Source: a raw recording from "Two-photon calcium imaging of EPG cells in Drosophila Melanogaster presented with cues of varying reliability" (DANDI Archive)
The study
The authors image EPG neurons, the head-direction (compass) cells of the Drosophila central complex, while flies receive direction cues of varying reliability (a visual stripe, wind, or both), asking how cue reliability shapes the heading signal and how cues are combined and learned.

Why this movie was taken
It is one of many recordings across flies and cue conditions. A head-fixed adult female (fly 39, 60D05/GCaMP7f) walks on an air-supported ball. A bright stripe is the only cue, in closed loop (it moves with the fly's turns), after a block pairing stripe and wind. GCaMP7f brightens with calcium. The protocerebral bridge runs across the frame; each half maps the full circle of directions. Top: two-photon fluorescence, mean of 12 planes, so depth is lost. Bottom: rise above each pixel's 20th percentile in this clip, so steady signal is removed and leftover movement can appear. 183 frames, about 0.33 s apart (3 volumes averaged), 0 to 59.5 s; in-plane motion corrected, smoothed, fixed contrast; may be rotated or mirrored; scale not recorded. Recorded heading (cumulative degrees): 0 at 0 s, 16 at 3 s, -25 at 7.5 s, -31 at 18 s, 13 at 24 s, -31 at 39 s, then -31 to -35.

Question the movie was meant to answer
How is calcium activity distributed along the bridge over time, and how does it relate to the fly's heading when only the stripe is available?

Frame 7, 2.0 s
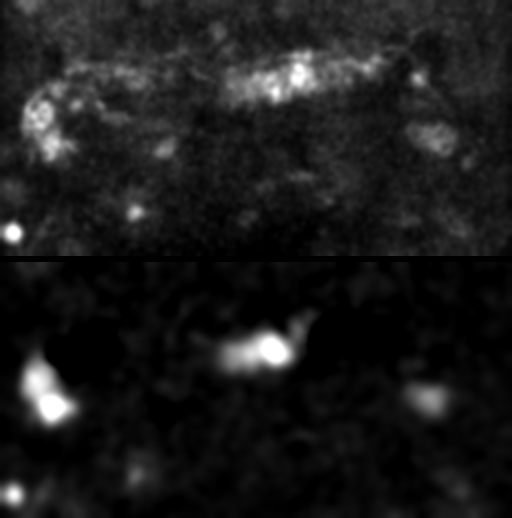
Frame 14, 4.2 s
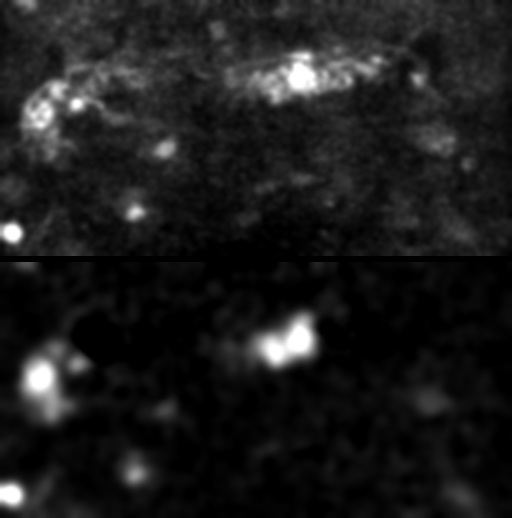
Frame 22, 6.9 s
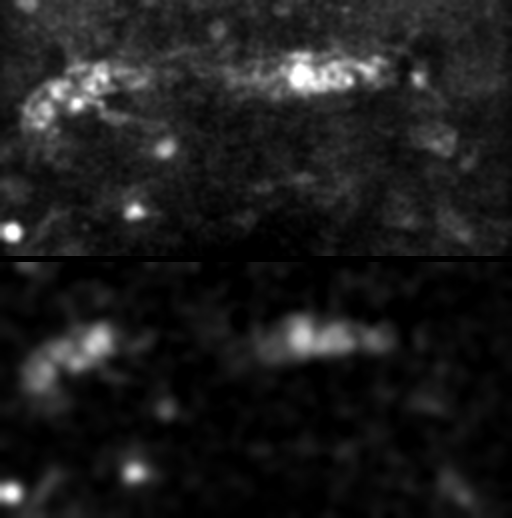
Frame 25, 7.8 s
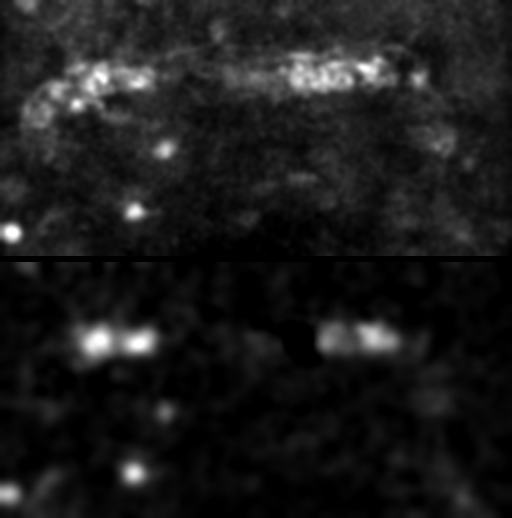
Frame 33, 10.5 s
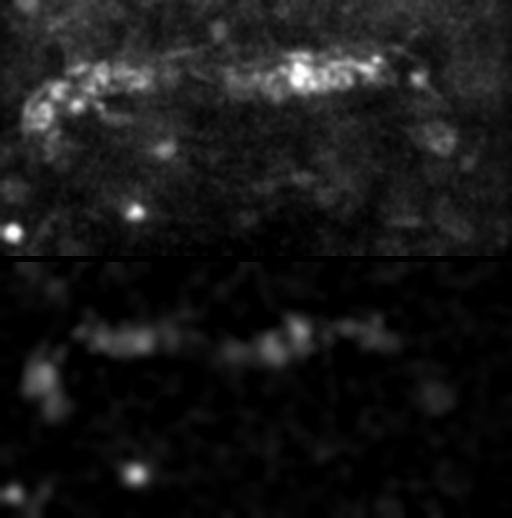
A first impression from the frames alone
The bump moves several times farther than the recorded turns predict. Seen: a heading range of about 40 degrees (16 to -25 or -31) carries each copy across roughly a third to a half of its half-bridge (compare 2.0, 7.8, 18.6 and 20.3 s). Established: each half-bridge maps the full circle, so one-to-one mapping predicts about a ninth. Inference: the ring may be running at high gain, for example self-motion over-weighted against a single visual cue, or a distorted map left by the stripe and wind pairing. It may also hop between two favoured places, so small turns near a boundary trigger large moves; intermediate positions at 15.4 and 38.6 s argue against a pure two-state switch. A heading-scale error is a mundane alternative.

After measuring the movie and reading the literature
Fourfold compass swing is inflated by baseline subtraction
In one fly the compass signal seemed to swing about four times farther than the fly turned, but much of that comes from subtracting a background measured while the signal never left one region; corrected estimates are between one and about two and a half times the turn.

The tests that would settle this, full-rate heading over the whole 300 s block with a block-wide baseline, cannot be run on the clip. The only same-fly comparison, the wind clip, gave no reliable gain. The result rests on one fly and 27 heading samples.

EPG compass cells hold one activity bump, copied in each half of the protocerebral bridge. The first reader saw both copies travel far for turns of about 40 degrees. The displacement is present in the processed signal: the left copy moves about 120 of a 264 px period, slope -4.15, and coupling to heading beats 20 of 20 time-shifted pairings.

Its size is inflated by processing. The fly stayed within about 50 degrees, so the bridge under the bump's centre was always lit. A percentile from that same minute removes this constant light and leaves the brighter flank, so the peak jumps from flank to flank. Raw signal at 72 px is bright at every heading while its neighbours change monotonically. A background that includes the same fly's wind recording lowers the slope to -1.5, or -2.4 after rescaling each position. In 3 of 3 other flies, 49 of 49 narrow-turning windows became steeper when baselined inside the window, with medians rising from about 1 to about 2.7-3.6.

The inflation may not be everything. Simulations calibrated to this bridge convert the external-baseline values into a true gain of about 2, and none of the 49 control windows reached fly 39's rescaled value. Only 1 of 49 reached the observed fourfold slope, and no simulation in that set reproduced it, so my model is incomplete. In the other direction, a tuning-curve fit is best at gain 1 with a bump width like fly 35's, but it is nearly flat and cannot even fix the sign. I therefore put the gain between 1 and 2.5, and fourfold at about 3%.

Flies 35 and 45 give slopes near -1 in the same heading format, against a general unit error. A tracking error in this fly, over-weighted self-motion and a locally stretched map are all untested. Hopping between two places is not needed.

The source paper scores offset consistency and uses a trial-wide tenth percentile. The nearest paper opened, PMC11537979, already allows for fly-to-fly gain variability. What is left is a caution: bump gain should not be read from a short clip baselined within a narrow heading range.

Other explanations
(a) Real local gain of about 1.5-2.5 on top of the inflation: about 50%. For: calibrated simulation, 0 of 49 control windows. Against: flat fit slightly favouring 1, no repeat in the wind clip. It could be uniform gain or a locally steep map with global gain 1; a 47 deg window cannot separate them. Fly 33 shows shallow and steep stretches. (b) Real gain of 4 or more: about 3%; external estimates would then read about -3 to -4. (c) Two favoured places with hops: not required; flank ROIs change gradually with heading and intermediate phases occur. Occupancy bimodality was not formally tested. (d) General heading-unit error: unlikely, as flies 35 and 45 give -1.15 and -0.75 to -1.05 in the same format. A ball-tracking scale error specific to fly 39 is untested. (e) Motion, focus, saturation: cannot explain a bilateral heading-locked shift over 100 px (inference); the clipped brightest spot (s about 320) could bias rescaled values slightly. (f) Projection and averaging: the 12-plane mean and 0.33 s averaging lose depth and speed but should not create gain (inference, untested). Excerpting 60 s and baselining inside it does inflate gain.

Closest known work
Nearest: PMC11537979 (opened, passages). It normalises for fly-to-fly variability in the gain of angular integration, citing earlier studies, and finds no clear orientation-dependent nonlinearity in several flies. Same: gain differs between flies. Differs: darkness, ellipsoid body; no gain value comparable with 2 or 4 in the passages read. PMC5440168 (opened, passages): bump makes large moves on small turns when P-EN output is blocked; here the circuit is intact. PMC9286743 (opened, passages): model of path-integration gain. PMC12321575: source paper, opened. PMC4704792: requested, not available. PMC11957252 (not opened): photometry dF/F choices. Left as new: only a measured warning that short-clip baselines inflate bump gain; a residual gain of about 2 in one fly would be a case of known variability.

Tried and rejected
Clip-baseline slope robust to lag, period and estimator: -4.2 to -4.35 at lags 0 to +0.9 s, but -5.2 to -6.05 with scaled, left-only or right-only estimators at lower R, with one outlier of +8.7. Within clusters slopes were smaller: -2.8 (heading above -10) and -1.15 (below -15). Step slopes -3.28. First simulation returned -3.74 for true -1; later ones -1.7 to -3.3. Late drift at constant heading was 113 to -161 deg with clip baseline, about 109-131 deg with external, so mostly the same artefact. Wind clip: sign unreliable (+0.1 and -0.35 externally). Gain fit: nearly degenerate.

